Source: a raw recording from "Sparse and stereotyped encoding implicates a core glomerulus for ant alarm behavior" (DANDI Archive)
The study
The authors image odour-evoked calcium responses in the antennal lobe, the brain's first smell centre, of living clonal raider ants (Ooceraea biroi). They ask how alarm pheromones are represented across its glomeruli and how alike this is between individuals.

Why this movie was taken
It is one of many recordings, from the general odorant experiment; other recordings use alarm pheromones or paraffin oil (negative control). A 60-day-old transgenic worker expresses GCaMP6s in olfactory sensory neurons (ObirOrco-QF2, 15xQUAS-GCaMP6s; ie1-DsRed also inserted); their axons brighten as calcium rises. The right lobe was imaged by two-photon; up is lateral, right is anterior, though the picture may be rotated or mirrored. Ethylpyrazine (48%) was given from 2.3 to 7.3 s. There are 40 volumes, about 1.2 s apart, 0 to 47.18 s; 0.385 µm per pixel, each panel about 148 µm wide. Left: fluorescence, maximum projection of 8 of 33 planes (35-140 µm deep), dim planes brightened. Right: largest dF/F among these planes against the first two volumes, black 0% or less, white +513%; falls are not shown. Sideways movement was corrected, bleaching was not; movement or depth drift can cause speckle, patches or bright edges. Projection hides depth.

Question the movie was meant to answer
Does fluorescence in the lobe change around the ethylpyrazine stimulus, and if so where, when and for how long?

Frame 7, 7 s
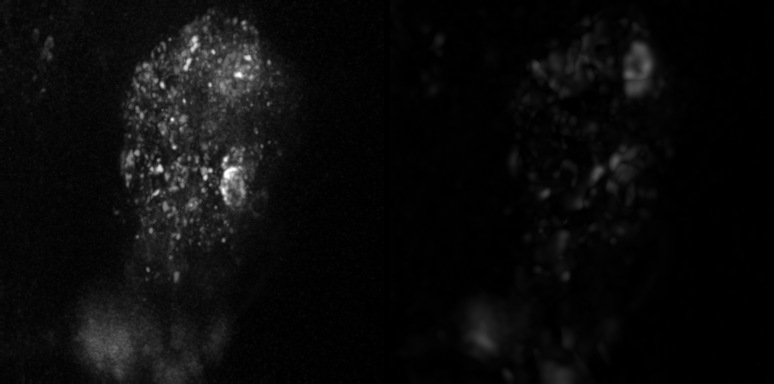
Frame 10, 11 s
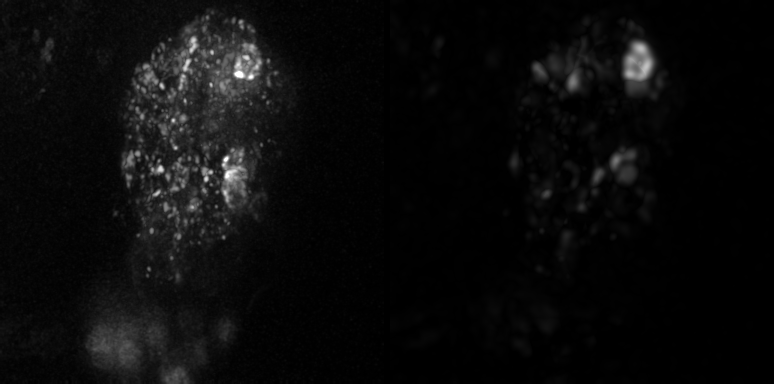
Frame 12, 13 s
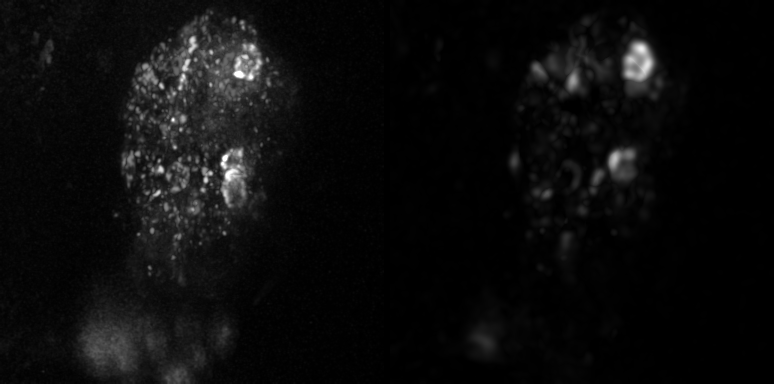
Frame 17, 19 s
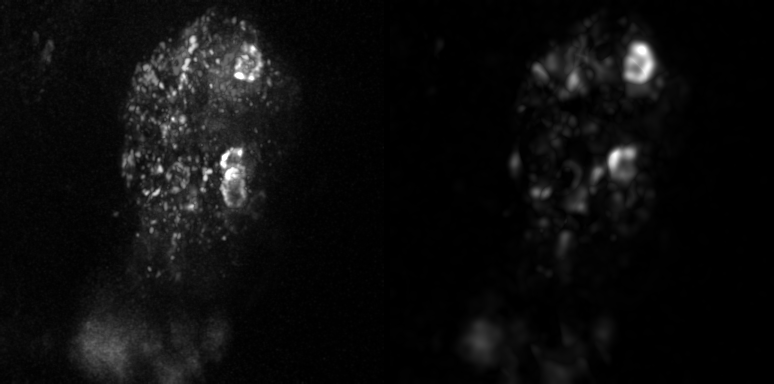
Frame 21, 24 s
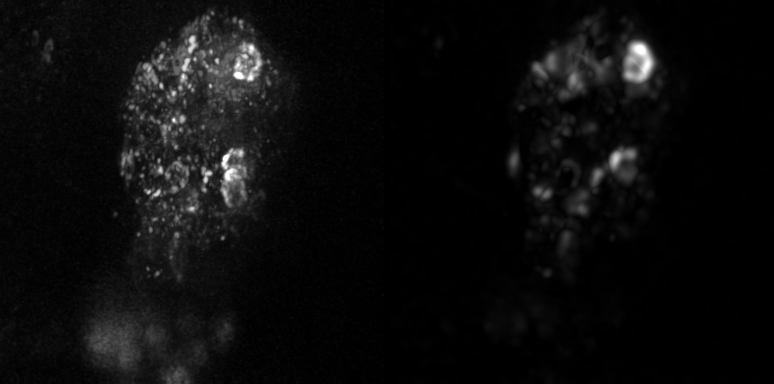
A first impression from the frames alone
Adjacent compartments start together but then separate: the lower one fades while its neighbour becomes a plateau. Seen: at 6-7 s both parts rise together. From 8 s the lobed part keeps brightening while the lower part stops, then fades gradually and is faint by 36-47 s. The notes mention the smaller part only once and do not follow it. Inference: these may be two glomeruli whose neurons use different receptors, one transient and one sustained. Because they lie side by side, a local tilt or general bleaching explains opposite courses poorly. Projected planes or scattered light from the bright neighbour are alternatives, although scattered light should follow the bright part.

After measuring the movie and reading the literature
Neighbouring smell regions rise together, then part
In one recording from one ant, a small region beside a strongly responding one stopped brightening as the odour ended, while its neighbour kept rising for about another 13 seconds; both stayed lit to the end, and whether they are separate structures at one depth could not be tested.

The deciding test, single-plane traces, cannot be run: only maximum projections of eight depths are supplied, and projection could have produced the straight border and perhaps the parting itself. The pair was seen once; 0 of 3 other ethylpyrazine movies show it.

Within this movie the parting is real in the pixels. Ethylpyrazine, given from 2.3 to 7.3 s, raised a bright anterior-lateral body and a small patch at its medial edge together, to 124% and 110% at frame 7. The body then climbed to about 368% by 21 s; the patch stayed near 95%. This held for 16 of 16 placements of the lower region and 12 of 12 of the upper, and only 1 of 34 responding patches elsewhere in the lobe had 0.9 of its gain by frame 7. The reported fade is mostly contrast: the patch sags to 0.82 of its early level, its far part to 0.90, and it is still lit at the end.

Light spilling from the body cannot be the whole cause, since the traces are uncorrelated from frame 9 (r = 0.02), though some spill probably props up the plateau. Against a biological reading, the tissue moved between frames 2 and 3, similarity to later frames dips at frames 6-8, when the regions part, small local offsets occur at frames 7-8, and in plain fluorescence the patch ends only slightly above its first level. The body itself splits into decaying and rising parts, which may be several units or depth drift.

The same ant's other 48% ethylpyrazine recording lacks even the bright body, unexplained. Two other ants have a persistent anterior body without this neighbour. Isopropanol in the same ant raises neither region above 14%.

My best reading, about 50%, is two neighbouring glomeruli with different time courses; projection or depth effects hold about 35%. Different receptors or local suppression are untested. Varied glomerular time courses, including prolonged ones, are known in ant projection neurons (PMC2841603) and fly sensory axons (PMC5960692), so at most this is one new case of a known kind. The source paper could not be read; the follow-up (PMC11265976) does not report it in the passages read. The archive's raw planes would decide it.

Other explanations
1. Projection or depth effect (another plane, or the flank of one tilted glomerulus, with slow drift or wobble): about 35%. For: a straight kinked border is what a maximum over planes gives where two planes cross; the upper body's pixels split into a decaying inner and a rising outer part (NMF); late/early runs 0.81-1.23 across the upper body; similarity dips at frames 6-8. Against: whole-lobe shift 0.3 px or less; later residuals do not follow a local movement measure (rho 0.03); the early notch. Raw planes would settle it.
2. Same kinetics with a lower ceiling in the lower patch (indicator, baseline or dim-pixel damping): about 10%. It would also stop early and hold.
3. Scattered light as the whole cause: under 5%; the lower patch does not follow the upper. As a contribution it is likely: spill past the right edge is about 20% dF/F at 8-10 px. Subtracting an assumed 10% of the upper gives 97, 61 and 45% at frame 7, frames 9-20 and 34-40, a truer transient.
4. Bleaching: could explain the 18% sag, not the stop at frame 8.

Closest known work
PMC2841603 (opened, passages): nearest in kind. Camponotus fellah projection neurons; glomeruli show early-peaking, phasic-tonic and prolonged courses, some peaking after odour offset. Same heterogeneity in an ant; differs in being output neurons and 1 s odours.
PMC5960692 (opened, passages): Drosophila ORN axons, GCaMP; on, off and prolonged glomerular responses to 10 s odours. Same cell class; different species and odours, no touching pair.
PMC11265976 (opened, passages): same ant, sensor and 48% ethylpyrazine; one change in time course reported (3-hexanone in PGb with age).
Left as new: only the instance, a touching pair in O. biroi sensory axons under ethylpyrazine, seen once.

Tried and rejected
Scattered light as the whole cause: rejected. Whole-field sideways movement: rejected. Dependence on region placement: rejected, 16 of 16 and 12 of 12. Display saturation as the cause of the plateau: rejected for the lower patch; few upper pixels reach the limit. Chance patch: 1 of 34 elsewhere reaches 0.9. A true overshoot at frame 7: undecided. A matching pair in other movies: 0 of 3. Single-plane test: impossible here.

